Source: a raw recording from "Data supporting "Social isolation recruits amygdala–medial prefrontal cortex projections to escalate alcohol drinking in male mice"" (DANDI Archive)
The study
The authors image neurons of the basolateral amygdala or medial prefrontal cortex in male mice, before or during social isolation, in a cued drinking task and a resident-intruder task. They ask how isolation and the amygdala-prefrontal pathway affect alcohol drinking and neural responses to alcohol and social contact.

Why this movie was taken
It is one of many resident-intruder recordings, here from mouse M1-2 before isolation, on a stimulation day. Prelimbic cortex is imaged through a GRIN lens with a head-mounted one-photon miniscope in the freely moving mouse; GCaMP7f brightens when a neuron is active. An unfamiliar juvenile, added roughly 70 s before the clip, is present throughout. The clip lies within the 5-minute period of 20 Hz red light on Chrimson-expressing amygdala axon terminals. Left: background-filtered fluorescence. Right: rise above each pixel's 25th percentile in this clip (a difference, not dF/F). 200 frames, 0 to 59.7 s, about 0.3 s apart, each averaging 3 raw frames. No scale; motion and bleaching uncorrected; view possibly rotated or mirrored. Social contact times are not stored. The excerpt was not chosen for its content and may be uneventful.

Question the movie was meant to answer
Which prefrontal neurons, if any, change their activity while a juvenile is present and amygdala terminals are stimulated, and when and where?

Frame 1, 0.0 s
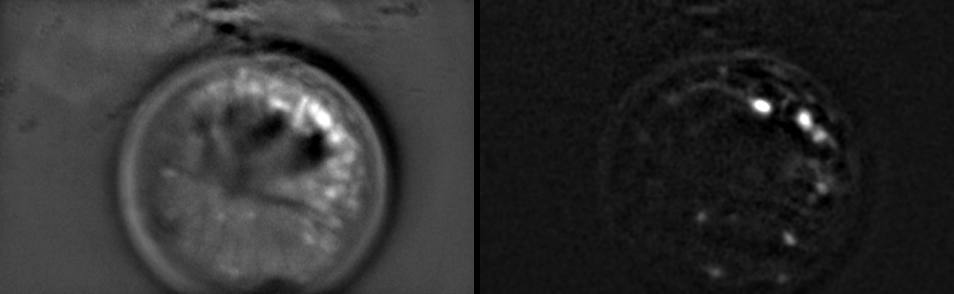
Prelimbic neurons signal in a sparse, intermittent way: each time a cell fires a burst, calcium enters through voltage-gated channels, binds GCaMP7f and brightens the soma, then is cleared more slowly than it entered, so fluorescence is a slowed trace of spiking. These neurons receive glutamatergic axons from the basolateral amygdala, which in mouse slices excite prelimbic pyramidal cells and also recruit local inhibitory interneurons (PMC4804386), so driving the terminals can raise some cells and suppress others. Here Chrimson-bearing terminals are already being driven at 20 Hz and a juvenile is already present, so the movie can show which cells fluctuate in this state, but not what either stimulus started.

At this moment activity is confined to a small subset. Two neurons in the densely labelled band near the lens edge stand far above their own low level, and a neighbour touching one of them is moderately raised. A few more cells, along the same side and across the opposite part of the field, are weakly elevated, while most of the tissue is quiet. Dark branching tracks through the fluorescence are probably blood vessels absorbing light. Whether the two strong cells are mid-burst or decaying cannot be told from one frame.

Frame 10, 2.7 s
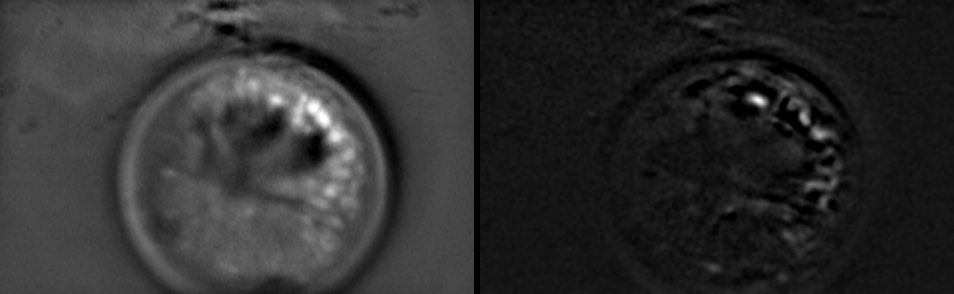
The two strong prelimbic neurons are coming down slowly from activity that began before the clip. Both stay well above their own low level through 2.4 s, dimming with no fresh rise, and their touching neighbour holds a moderate level. In mouse cortex GCaMP7f halves within a few tenths of a second after a response (PMC10060165), so this decline is slower than the indicator alone. Declines over several seconds are also usual in these mice without stimulation, so waning firing and slow clearance, for instance in cells holding much indicator, both remain open. The weakly active cells across the field fade, one nearly to background by about 1.8 s, while one weak cell farther along the dense band appears by about 1.5 s. Amygdala drive continues throughout, so neither change can be assigned to the light or the juvenile.

At 2.7 s, paired bright and dark edges appear around many cells, vessels and the lens rim at once. This is image displacement, probably from a head movement, not synchronous firing; the strongest cell still appears active, but smaller changes cannot be judged here.

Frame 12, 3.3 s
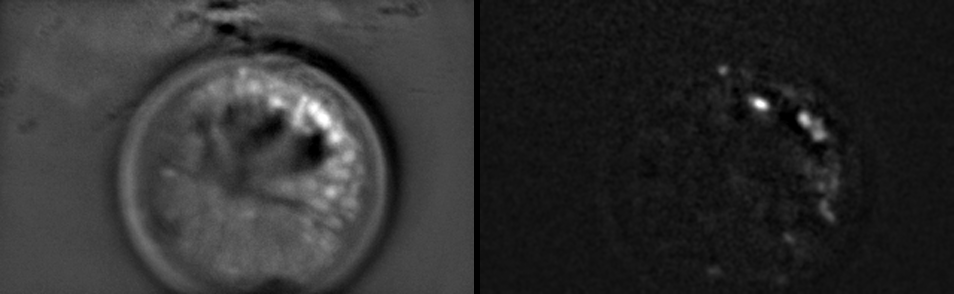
The same small prelimbic ensemble is still active, and one further neuron is probably starting a new burst. With the tissue back in register at 3.3 s, the two strong cells and the touching neighbour again stand well above their low levels. The widespread edges at 2.7 and 3.0 s have vanished together within one frame, which supports displacement over synchronous firing. Elevation lasting more than 3 s fits continued firing in the strong cells or slow clearance of a large calcium load.

A small neuron near the lens edge, beside the strongest cell, has been weakly raised since the start of the clip and is clearly brighter at 3.3 s, nearly double its earlier level. A rise from an existing low signal suits new calcium entry, though motion at 2.7 and 3.0 s blurs its exact start. Several cells farther along the dense band are weakly raised, but their onset was hidden. Nothing here links this recruitment to a contact or to particular light pulses.

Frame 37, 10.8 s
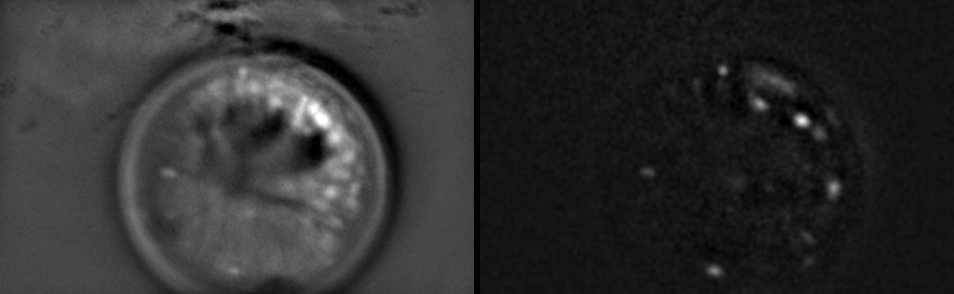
The active prelimbic ensemble is turning over cell by cell rather than rising together. The neuron that led at 3.3 s wanes steadily to 10.8 s, as does the touching neighbour. At the second strong site the signal falls until about 7 s, then brightens sharply by 8.4 s and becomes the brightest. Its peak has moved inward by then: the inner side climbs well above its 0 s level while the outer side barely recovers. An overlapping neighbour has therefore probably taken over from the earlier cell. An isolated neuron on the opposite side starts up by 4.2 s, peaks near 5.7 s and takes about 4 s to halve. A cell near the lens edge and another farther along the dense band rise by about 7.2 s, and one across the field appears by 9.0 s. The small cell near the lens edge climbs until about 5.4 s and stays raised, confirming its recruitment.

A dim, broad patch beside the former leader builds by 5.7 s and persists, probably out-of-focus cells or neuropil.

Since the 20 Hz drive is sustained, these staggered onsets suggest that local inhibition, other inputs or behaviour help set when each cell fires; none can be tied to a contact.

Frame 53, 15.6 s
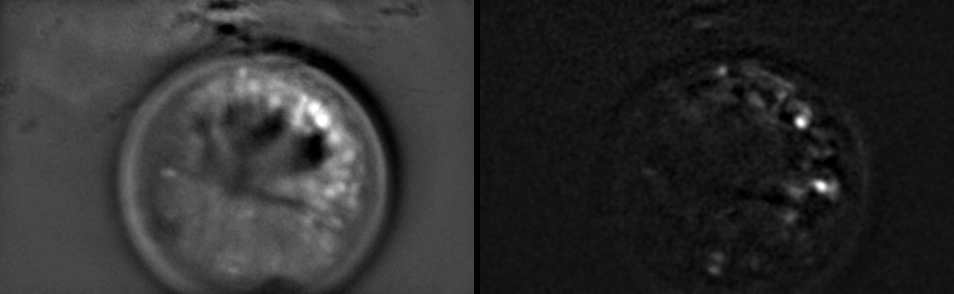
Prelimbic activity is still passing from cell to cell, now often between close neighbours. The leading neuron dips slightly by 10.8 s, then brightens again to a higher level by about 13 s, so it has probably fired anew rather than simply clearing one burst. Farther along the dense band, a second cell beside the one active at 10.8 s rises moderately by 11.7 s, holds, then brightens sharply between 15.0 and 15.6 s, probably a new burst on residual calcium. Meanwhile the older cell near the lens edge and the isolated cell opposite fade. A faint spot appears beside the waning cell at the far side from about 13.5 s, and another below the dense band at 14.1 s; both persist and are probably newly recruited. A third cell, beside the lower pair, is just emerging at 15.6 s.

From 14.7 s, edged contrast along vessels and the lens rim indicates slight displacement, so the crescent shape beside the leader is uncertain. The late brightening is too strong and local for that. Neighbours rising seconds apart could share inputs, but overlapping out-of-focus light could also contribute.

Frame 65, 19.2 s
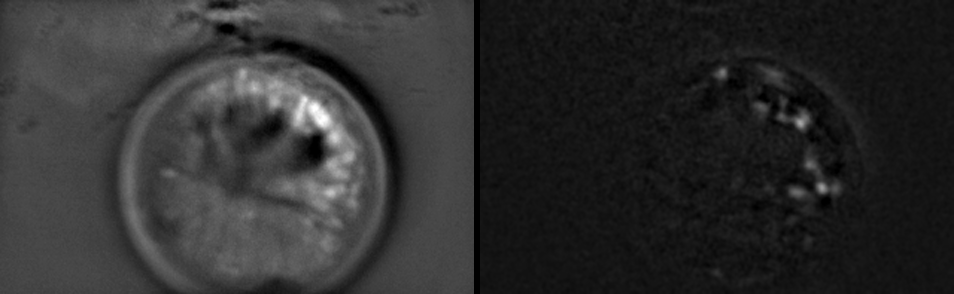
The two strongest prelimbic neurons are now winding down while weaker neighbours take up activity. The long-lasting leader dims from about 15.9 s, as does the cell farther along the dense band that had brightened sharply. Both are still raised at 19.2 s; thinning firing or slow clearance could each give a fall over about 3 s. A cell between them becomes distinct by 16.8 to 17.4 s and remains raised. Another, touching the leader, appears around 17.1 s and persists, so both are probably newly recruited, at modest levels. A third, beside the lower pair, peaks near 16.2 s and then eases to a steady level. The far-side cells fade almost to background.

Beside the leader, the thin crescent comes and goes with the vessel and rim edges, so its shape is displacement. A compact lobe on that side nevertheless remains at 16.8 s, when the edges have receded, and is probably an overlapping active cell.

With the drive unchanged, this handover fits shifting local excitation and inhibition, though adaptation in the leading cells could also contribute; behaviour is unknown.

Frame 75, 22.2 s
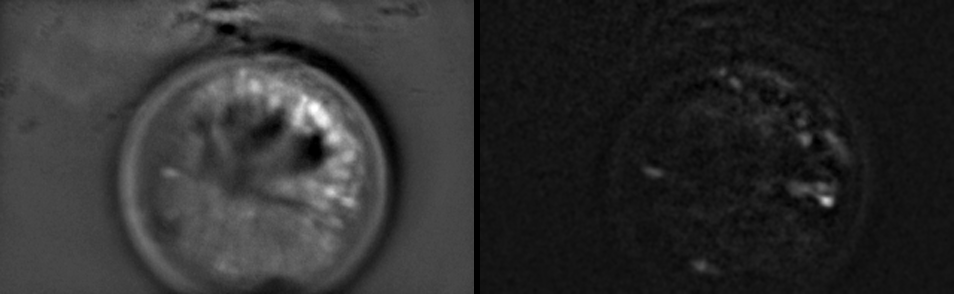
Prelimbic activity has moved to a different set of neurons, with new cells joining one at a time as the old leaders drop out. The group around the former leader keeps waning and is close to its low level by 22.2 s, as does the cell that had risen between the two groups. Beside the lower pair, a neuron absent at 20.1 s appears by 20.4 to 20.7 s and climbs in steps to become the strongest at 22.2 s. A climb over about 1.5 s suggests accumulating calcium from repeated firing rather than one brief burst. Its neighbours stay moderately raised.

A cell on the far side rises quickly to a peak near 21.3 s and is already easing at 22.2 s, and one just below the former leader emerges gradually and is clear by about 21.3 s. An elongated signal near the lens edge rises between 19.5 and 20.4 s while the rim beside it stays unchanged, so it is probably a neuron; from about 21.6 s displaced rim blurs its outline. An isolated cell opposite brightens only at 21.9 to 22.2 s, when rim edges reappear, so displacement could contribute.

Distant cells joining within seconds could share an input, but separate onsets argue against one synchronous drive.

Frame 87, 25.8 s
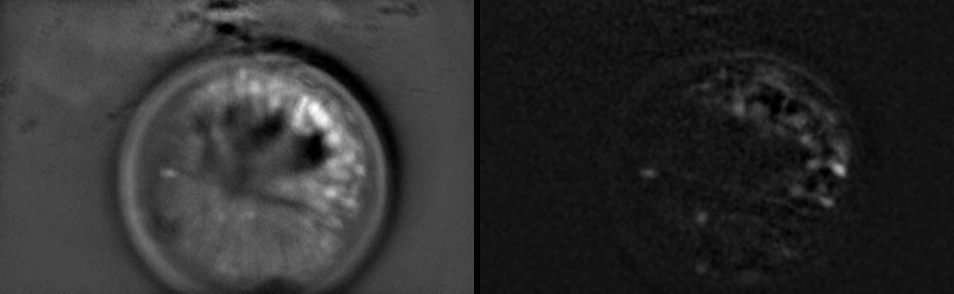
Prelimbic activity is passing to another neuron in the dense band as the previous leader winds down. That leader dims steadily from 22.2 s, halving in a little over 3 s, and remains above its low level at 25.8 s. Its elongated neighbour strengthens slightly by 22.8 s, then fades. The declines could reflect thinning firing or slow clearance. Near the lens edge, a compact cell emerges at 24.3 to 24.6 s and climbs to become the strongest by 25.8 s, probably as repeated spikes accumulate calcium.

The far-side cell fades, and another small cell is weakly raised from 24.0 to 25.2 s. A far-side spot becomes distinct at 25.8 s. The isolated cell opposite nearly vanishes at 23.4 s, then jumps at 24.0 s and decays smoothly while the displacement reverses, so a fresh burst is likelier than motion.

The elongated signal near the lens edge merges with displaced rim around 23 to 24 s, when paired dark gaps run along the edge, and fades afterwards; its earlier compact onset still favours a neuron. The amygdala drive is unchanged, so it does not by itself explain this handover.

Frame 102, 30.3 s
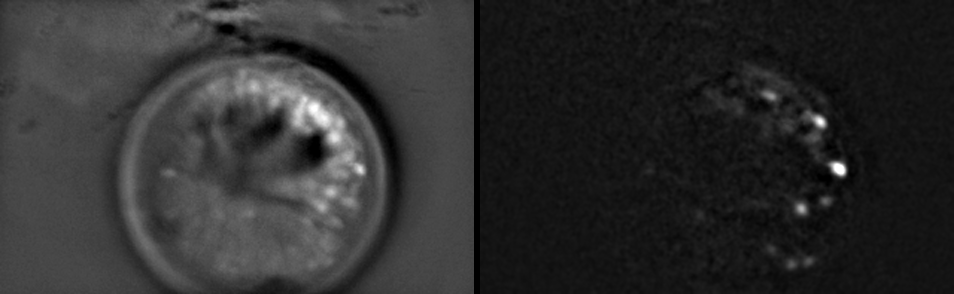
Prelimbic activity is strengthening again, as several separated neurons join one after another while the leader keeps climbing. The compact leader near the lens edge rises until about 29.7 s and is barely lower at 30.3 s; a climb lasting over 5 s points to repeated spiking. Farther along the edge, a neuron emerges near 27.0 s, peaks about 29.1 s and has lost roughly a fifth by 30.3 s. In the lower pair, one cell jumps between 28.2 and 28.8 s, then dims slowly, while its neighbour stays modest. A far-side group grows from two weak cells at 27.3 s to three by about 29 s, and another dense-band cell emerges from 29.4 s and is distinct by 30.3 s.

These onsets spread over about 2.5 s. A shared input is possible, but active cells are numerous enough that chance overlap would produce such a group, so it is weak evidence for one. The dark patch beside the leader may be a filtering artefact rather than inhibition.

The far-side spot distinct at 25.8 s peaks at 26.1 s and then decays over several seconds, as a neuron would, so it was probably active rather than displaced. The isolated cell opposite fades gradually in the same way.

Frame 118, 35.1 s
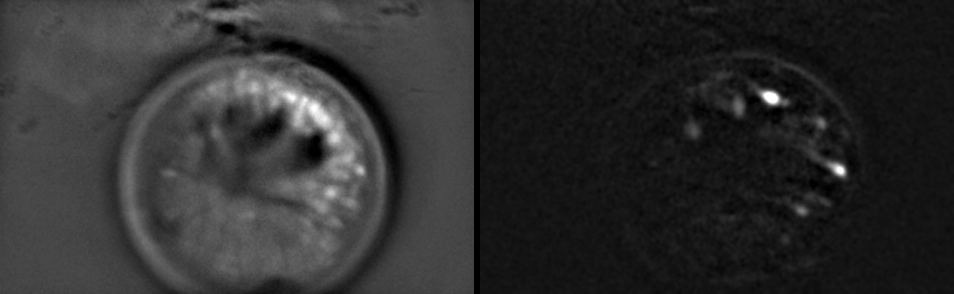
Prelimbic activity is shifting along the dense band, as the neuron that was just emerging at 30.3 s becomes the strongest while most of the recent cluster winds down. It brightens quickly to about 32 s, levels off, then climbs again from 34.2 to 35.1 s, so a second bout of firing has probably added calcium. Two neurons on its inner side follow in turn: an elongated one, faint at 31.8 s, is clear by 32.4 to 32.7 s and holds, and another emerges at 33.9 s and is distinct by 34.2 s.

The lens-edge leader stays very bright but loses about a third from its peak near 29.7 s, and its neighbour along the edge declines faster. A cell touching that neighbour brightens at 30.6 to 31.2 s and fades over about 3 s, and the far-side group nearly disappears. If a shared input drew the cluster together, it did not keep the cells in step afterwards, so local inhibition, separate inputs or different clearance rates probably shaped each decay.

Streaks and the rim arc at 35.1 s indicate displacement, so the leaders' tails are not reliable evidence of active dendrites or new cells. The lens-edge leader's tail was also faint when its soma was brightest.

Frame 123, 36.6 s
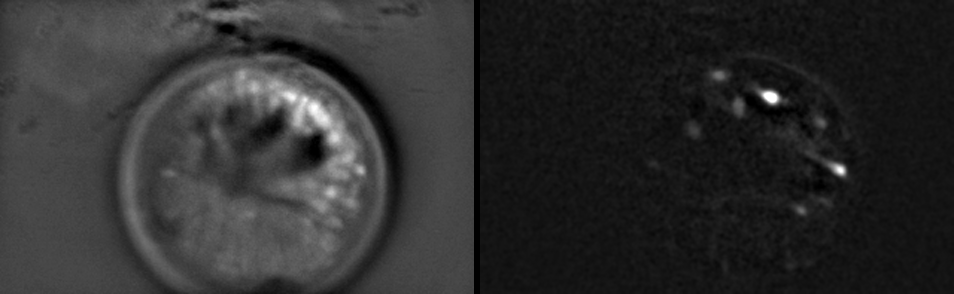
Prelimbic activity is held in the dense-band leader while one more cell joins on the inner side of the band. The dense-band leader keeps a near-constant peak through 36.6 s, so repeated firing is probably replacing the calcium it pumps out. The lens-edge leader also looks very bright but is still sinking gradually, so it may be firing less or only clearing slowly. Near the lens edge, beside the elongated neuron, a new cell is faint from 35.1 s, clear by 36.0 s and stronger by 36.6 s, a gradual climb that suggests several spikes rather than one. The elongated neuron holds, the cell inward of it eases slightly, and the lower pair weakens.

This extends the staggered recruitment seen earlier, with close neighbours active at different times under the same amygdala drive.

The lens-edge leader's tail persists as the rim arc weakens at 36.0 to 36.3 s, so a dendrite or out-of-focus neuropil is possible, but the tail strengthens while the soma fades, which leaves a vessel edge at least as likely. The dark patches near the leaders at 35.4 to 35.7 s mostly recede, and are probably displacement or filtering rather than inhibition.

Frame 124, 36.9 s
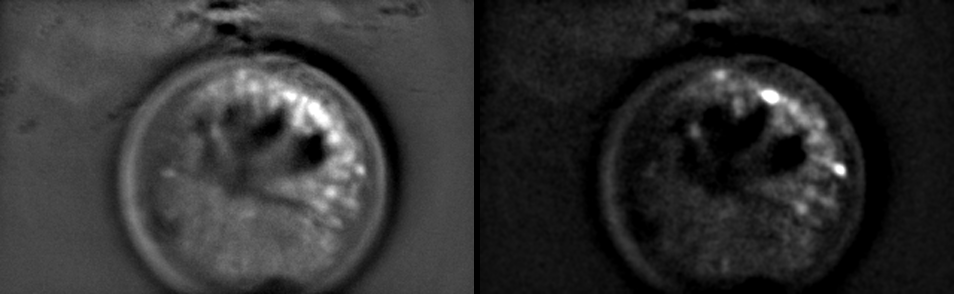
The same two leading prelimbic neurons probably remain active, but this frame does not show the population firing together, although the whole dense band brightens within 0.3 s. The rise reproduces the resting picture of the tissue: every labelled cell gains roughly in line with its usual brightness, vessels turn darker, and even the lens rim and marks outside the lens, which hold no imaged neurons, appear. Calcium entry could not do that, so a step in illumination or detector gain is much the likeliest cause. A shift would give paired edges instead, and these are not dominant.

Real firing may be hidden beneath the step. Both leaders still stand out well above their neighbours, which fits the sustained firing inferred earlier, but the cell that joined at about 36 s can no longer be judged against the raised band. The darker vessel regions likewise do not show inhibition. Whether the step is related to the stimulation light cannot be told from this frame.

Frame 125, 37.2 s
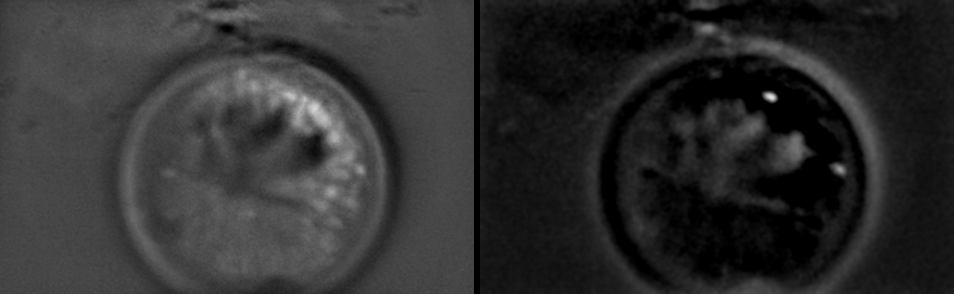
The two leading prelimbic neurons still hold raised calcium, while the apparent silencing of the rest of the population is almost certainly not inhibition. Within 0.3 s the dense band falls below its own low level, while the vessel regions and the dark surround of the lens rim rise. This is the reverse of the 36.9 s pattern: the resting picture of the tissue has lost contrast everywhere, including where there are no neurons. GCaMP7f releases calcium too slowly for such a uniform drop, and inhibition would not brighten vessels, so illumination or detector gain has probably fallen. The 36.9 s change was therefore a brief excursion, not a lasting step.

Both leaders remain above their low levels despite this loss, which strengthens the case for real, sustained calcium elevation, probably from continued firing. Their smaller, dimmer peaks cannot be read as decay, and weaker cells, including the one that joined near 36 s, may be hidden rather than silent.

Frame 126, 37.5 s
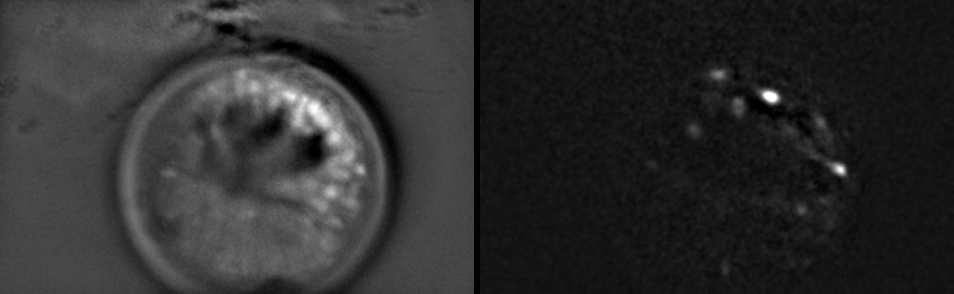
The prelimbic ensemble seen before the disturbance is still active, so the apparent silencing at 37.2 s did not reflect neurons shutting down. By 37.5 s the vessels, lens rim and surround have returned close to their usual levels together, and the same few cells stand out. Such a complete reversal within 0.3 s supports an illumination or detector fluctuation.

Both leaders remain very bright and are only slightly below their levels at 36.6 s, so their calcium simply carried across the excursion, whether held up by further spikes or clearing slowly. The cell that joined near 36 s is again distinct beside the lens edge, as are the elongated neuron and the cell inward of it, confirming that these weaker cells were hidden rather than inhibited. No clearly new neuron has joined.

The lens-edge leader's tail returns with almost no rim arc, which would suit a dendrite or out-of-focus neuropil, but it borders a dark vessel region, so a displaced vessel edge remains possible.

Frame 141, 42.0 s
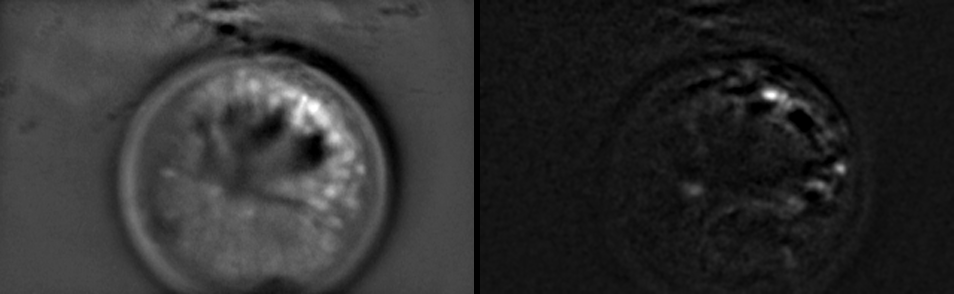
Prelimbic activity is easing in both leading neurons while close neighbours begin to take a turn. The dense-band leader remains the brightest but wanes gradually to 42.0 s, and the lens-edge leader dims as well. The cell that joined near 36 s and the elongated neuron also fade. Just inward of the lens-edge leader, a cell not evident at 38.4 s appears at 39.0 s, peaks by 39.3 s, then eases to about two-thirds and holds that level to 42 s, so it has probably kept some activity. A neighbour touching the dense-band leader rises weakly from 41.1 s, before the tissue shifts, and is probably being recruited. Away from the dense band, an isolated cell is faint from 39.0 s, steps up at 41.4 s and persists, so it is probably newly active.

The lens-edge leader's tail largely disappears by 39.0 s while its soma stays bright, as contrast shifts along the adjacent vessel, so a displaced vessel edge now looks likelier than a dendrite. Rim and vessel edges at 42.0 s mark displacement, so the other brightening around the vessels between the leaders at that moment is not secure evidence of recruitment.

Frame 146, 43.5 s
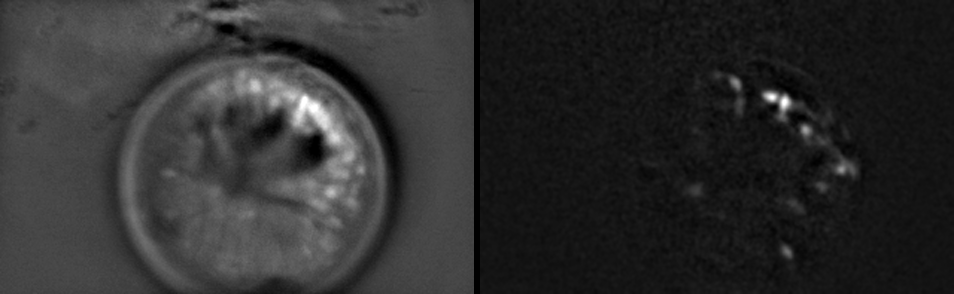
Prelimbic activity is spreading again along the dense band, with several cells joining beside a leader that is slowly dimming. The leader falls gradually to 43.5 s, while the neighbour touching it strengthens sharply from 42.3 s and nearly matches it by 43.5 s. Farther along the band, a cell becomes distinct at 42.3 to 42.6 s and then eases slightly, and another appears beside the lens-edge leader. A cell between the two former leaders emerges at 42.9 s and climbs through 43.5 s, as does a cell away from the band that was only faint at 42.0 s. These continuing climbs suggest repeated spikes. The isolated cell active since about 41 s fades, as does the lower group.

The rises continue as the displacement edges recede, so they are probably real firing, though the edges may have hidden exact onsets. The streak beneath the farther cell lies where the elongated neuron was active earlier and has been fading, so it is probably that neuron's remaining signal rather than a new dendrite.

Clustered onsets would fit a shared input, but chance grouping would too, and neither the constant drive nor a contact can be assigned as their cause.

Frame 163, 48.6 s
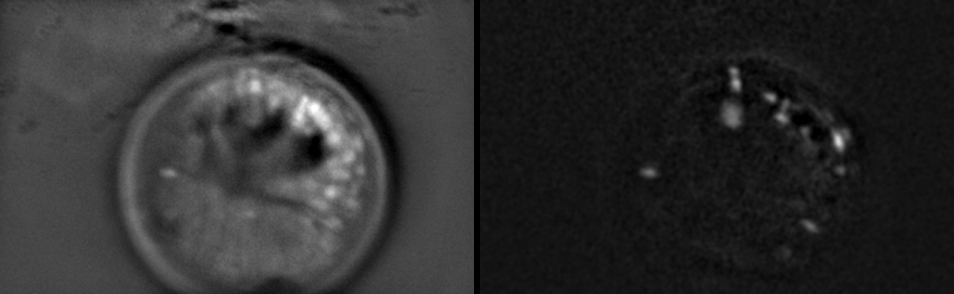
Prelimbic activity is leaving the dense-band pair and reappearing in separate places, some far apart. The pair dims slowly from 43.5 to 48.6 s. The cell just inward of it peaks near 45.3 s and its neighbour along the band near 44.4 s; both then fall over several seconds. Near the lens edge, where the streak lay, two neighbouring neurons brighten: one is new, climbing from 44.7 s to about 46.8 s, and the other, active since 42.6 s, steps up again at 45.3 s. Vessel edges at 45.3 s briefly join them into a streak, but both spots outlast the displacement and decay smoothly. Farther along the lens edge, a neuron builds from about 45 s to become the strongest at 48.6 s, probably as repeated spikes accumulate calcium. An isolated cell on the opposite side appears over 47.1 to 47.7 s and remains raised, suggesting a fresh burst.

By 48.6 s a broad, diffuse patch, first visible at 48.3 s, and a compact cell below the dense band have also appeared. The patch is wider than the focused somata, so it is probably an out-of-focus neuron or neuropil.

The dark gaps nearby are not secure inhibition.

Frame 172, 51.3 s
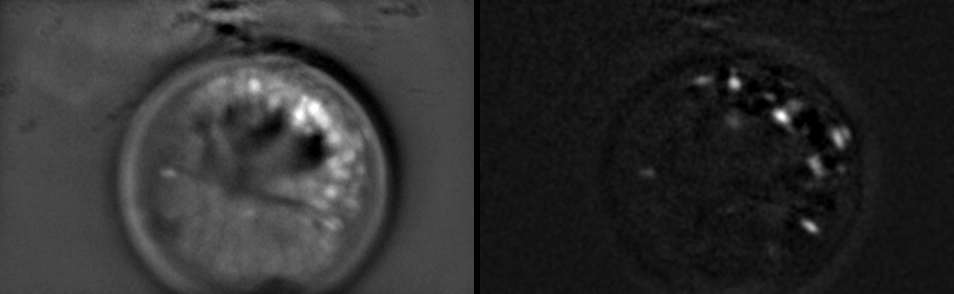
Prelimbic activity is spreading through separate neurons as the earlier ones wind down. The neuron that led at 48.6 s dims gradually while one touching it brightens between 48.6 and 49.8 s, leaving a pair; the isolated cell opposite fades. A compact cell near the lens edge jumps by 49.2 s and eases slowly, while a cell beside it appears at 49.5 to 49.8 s and is distinct by 50.4 s. The compact cell below the dense band climbs to about 49.8 s, confirming its recruitment, then weakens. On the inner side of the band, one cell grows from about 49.5 s to become the strongest at 51.3 s, and another emerges at 50.4 s and strengthens. These climbs over a second or more suggest repeated spikes.

The broad patch fades in place over nearly 3 s without sharpening, which favours declining calcium in an out-of-focus neuron or neuropil over displacement.

Onsets spread over about 2 s again argue against one synchronous drive. The enlarged dark gaps and the haze beside the strongest cell vary with rim edges, so neither inhibition nor another recruit is secure.

